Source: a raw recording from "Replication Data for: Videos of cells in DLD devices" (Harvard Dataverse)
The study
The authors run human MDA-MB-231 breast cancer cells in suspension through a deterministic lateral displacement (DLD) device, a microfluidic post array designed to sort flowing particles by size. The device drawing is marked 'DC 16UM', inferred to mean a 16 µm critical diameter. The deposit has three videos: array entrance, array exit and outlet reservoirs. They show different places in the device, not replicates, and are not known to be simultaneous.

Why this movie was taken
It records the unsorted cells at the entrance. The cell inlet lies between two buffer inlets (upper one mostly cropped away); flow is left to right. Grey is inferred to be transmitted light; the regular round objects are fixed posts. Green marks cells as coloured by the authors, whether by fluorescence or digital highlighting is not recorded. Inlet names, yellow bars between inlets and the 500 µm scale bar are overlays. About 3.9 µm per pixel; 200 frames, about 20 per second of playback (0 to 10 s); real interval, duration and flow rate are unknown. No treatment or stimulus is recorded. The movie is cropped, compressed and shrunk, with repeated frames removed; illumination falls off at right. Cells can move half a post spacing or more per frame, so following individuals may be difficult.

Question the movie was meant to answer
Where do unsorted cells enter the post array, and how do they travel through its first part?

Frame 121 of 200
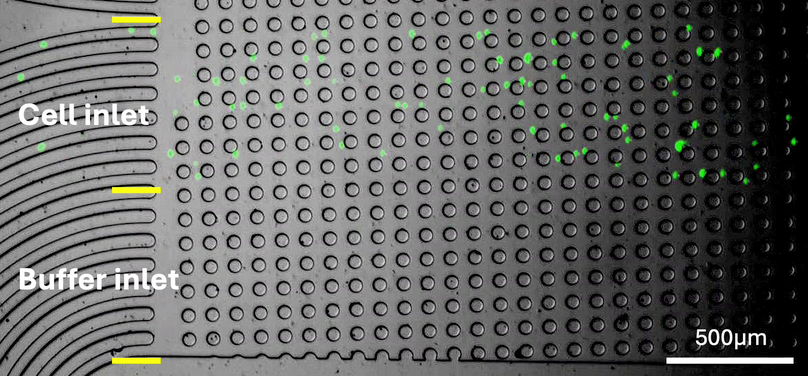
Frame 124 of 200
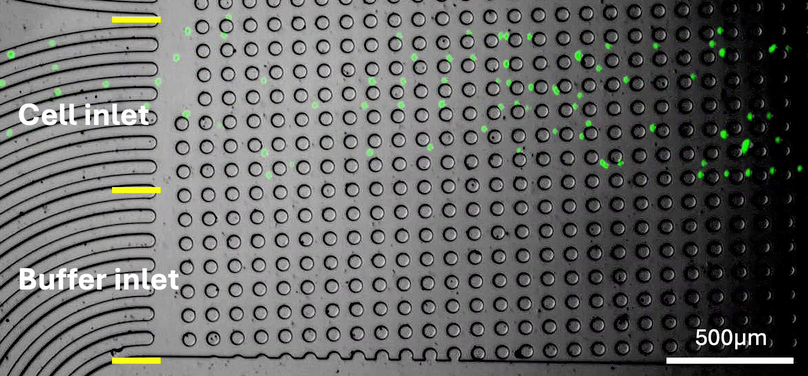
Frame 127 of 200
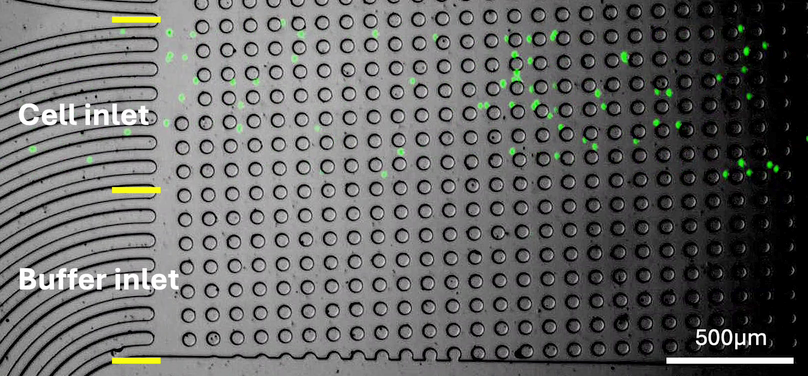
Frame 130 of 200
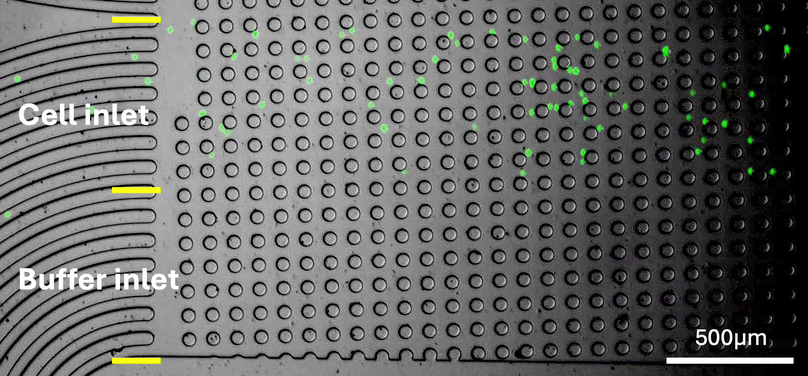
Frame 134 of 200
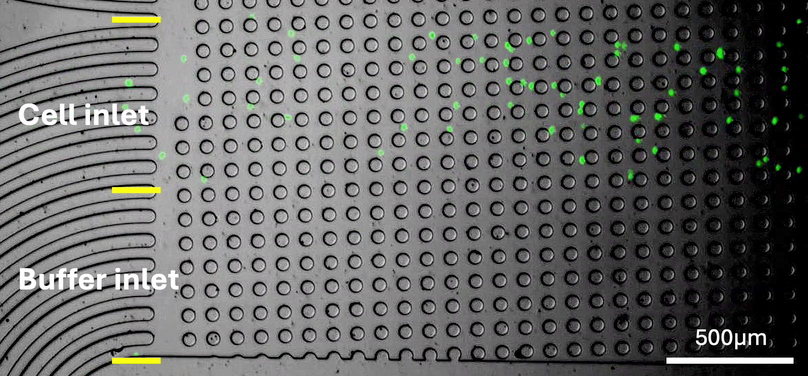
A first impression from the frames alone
Speed along a bumped lane may report effective size. The notes measured about 1 column per frame for two large patches riding a row, about 0.7 for the smaller elongated follower in the same row, and about 0.6 for a compact mark above another row. Flow near a post is slowest at its surface, so a bulkier bumped particle, whose centre is held farther out, should travel faster. If so, forward speed could separate cargo by size within this short view, where the tilt gives only about one row of sideways separation. A large patch at frames 127-139 moved at only about 0.5 column per frame, so shape, depth or softness would also have to matter. The link to size is inference from a few tracks.

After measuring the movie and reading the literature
Bigger deflected cells travel slightly faster, very loosely
Among cancer cells that stayed above one row of posts for a long stretch of a size-sorting chip, bigger-looking cells and clumps tended to move forward somewhat faster, but the link is too weak to read a cell's size from its speed and vanishes when shorter stretches are included.

What cannot be tested here comes first: true cell diameter, depth, bead calibration and a second movie are all missing, and the size trend fails at short gates.

A DLD array sorts because small cells slip between tilted post rows while large ones are deflected along a row. The reader noticed that two large patches riding a row moved at about one column per frame and a smaller follower at 0.7, and asked whether speed reports size.

Four of the five quoted speeds are real: 1.01, 0.97, 0.70, and about 0.55 for a slow large patch that contradicts the idea. The fifth mark was not identified.

The dominant control on speed is position between rows. Cells leave the inlets at nearly one height in each gap, drift about 0.03 row per column relative to the tilted rows, and reach the posts together about 13 columns in. There 268 of 296 tracks slow by more than a quarter. Speeds compared between columns therefore mislead.

In 48 tracks that stayed above one row for at least eight columns, speed rose with patch area (rho 0.40; within rows p 0.009; 0.44 with area measured upstream in 38). Linkers that ignored area and phase gave the same trend. In the free lane area had no effect (rho 0.03, n 374), and area predicted which cells kept their row, so it carries size information.

The evidence against is as plain. Area does not predict speed at four or five columns (n 205, 135), and unambiguous links alone give 0.29, p 0.12, at eight. Two rows run the other way (n 5 and 4). Only 11 of 19 large cells beat the median. The 32 cells that kept their row to the exit show no clear trend (rho 0.20, p 0.27). R2 is 0.15. Phase predicts speed better than area does (-0.70), leaving area a partial rho of 0.24.

A simple 2D Stokes calculation predicts fast zigzag cells, the slowest speed just above the critical size, then rising speed, in roughly the observed range. That supports the mechanism but does not show it; depth, sticking and softness remain possible.

A published simulation already states the pattern (PMC12177873). The record reports no speeds, and the source paper was not found. The interpretation fits long one-row runs in this movie, weakly. What is left as new is a tentative example in cells, not a size readout.

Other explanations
1. Location rather than size. Cells enter at one common phase, drift about 0.03 row per column and slow together when they reach the posts (268 of 296 tracks). About 90% likely to mislead comparisons across columns; it does not explain the in-row difference at f159-186.
2. Selection by the long-run gate. Correlation is absent at 4-5 columns and present at 7 or more. Short runs include cells about to cross, so this may be dilution, or the trend may apply only to a selected set. About 35% that the size trend is not general to bumped cells.
3. Depth. Upstream speed predicts bumped speed only weakly (rho 0.19, p 0.26, n 38). Not excluded; about 25% as contributor.
4. Brief sticking. Near-zero step fraction tracks speed (rho -0.82), but the median step also rises with area (rho 0.46). Slow dead water and adhesion cannot be told apart. About 25% as contributor.
5. Shape or softness. Speed vs aspect rho 0.22, p 0.13. The slow large patch is unexplained by size.
6. Row-specific flow. Two rows run against the trend (n 5 and n 4), three with it. Row-centred rho 0.32, p 0.03. About 15%.
7. Crowding. rho 0.13, p 0.38. About 5%.
8. Tracking or blur. Free-lane rho 0.03, n 374; the trend survives linkers without area or phase, but at 8 columns falls to 0.29, p 0.12 with unambiguous links only. About 10% as main cause.

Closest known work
Nearest: PMC12177873 (opened; Hydrodynamic Chromatography with DLD Effect, 2025), numerical. Same: in a slanted post lattice larger supercritical particles are faster, critical ones slowest, the smallest zigzag ones fast again; it proposes speed as a second separation axis within a size group. This is the reader's idea in print. Differs: simulated rigid Brownian micron particles, 14 deg tilt. What is left as new: only a weak, gate-dependent example in living cells from one movie.
PMC5052630 (opened in part): red cell trajectories in DLD set by deformability; no speed-size relation in the passages read.
PMC9145823 (opened in part): automated detection and bumped/zigzag prediction; no speed-size relation in the passages read.
PMC13118485 (opened in part): size-dependent routing of spheres and clusters in a near-identical array; outlet, not speed.
PMC7559514 (not opened, abstract only): advection-diffusion-hindrance model of DLD transport.

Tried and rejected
- Comparing raw speeds between patches in different columns: rejected, speed changes twofold with row phase.
- Irregular playback as cause: upstream modal step stable. Frames repeated in the original were removed before release, so real time between frames is still unverified.
- A change of post geometry near x=480: one lattice fits 339 of 371 detected peaks, and phase drift accounts for the slowdown.
- Area bias from illumination: median area 39-44 px over x=450-730; upstream and downstream area agree (rho 0.94).
- Could cropping, shrinking, compression or projection have made the trend? Blur that enlarged fast cells would show in the free lane and does not (rho 0.03, n 374). The view is one projection, so depth differences are hidden, and the short field limits runs to about 12 columns, which forces the gate. The excerpt therefore could shape the strength of the trend.
- Speed as a size readout over all fates: rho -0.16.
- First model run started particles at one height on a coarser grid and showed only bumping; rerun with smaller sizes recovered zigzag. One script failed on syntax and was rerun.

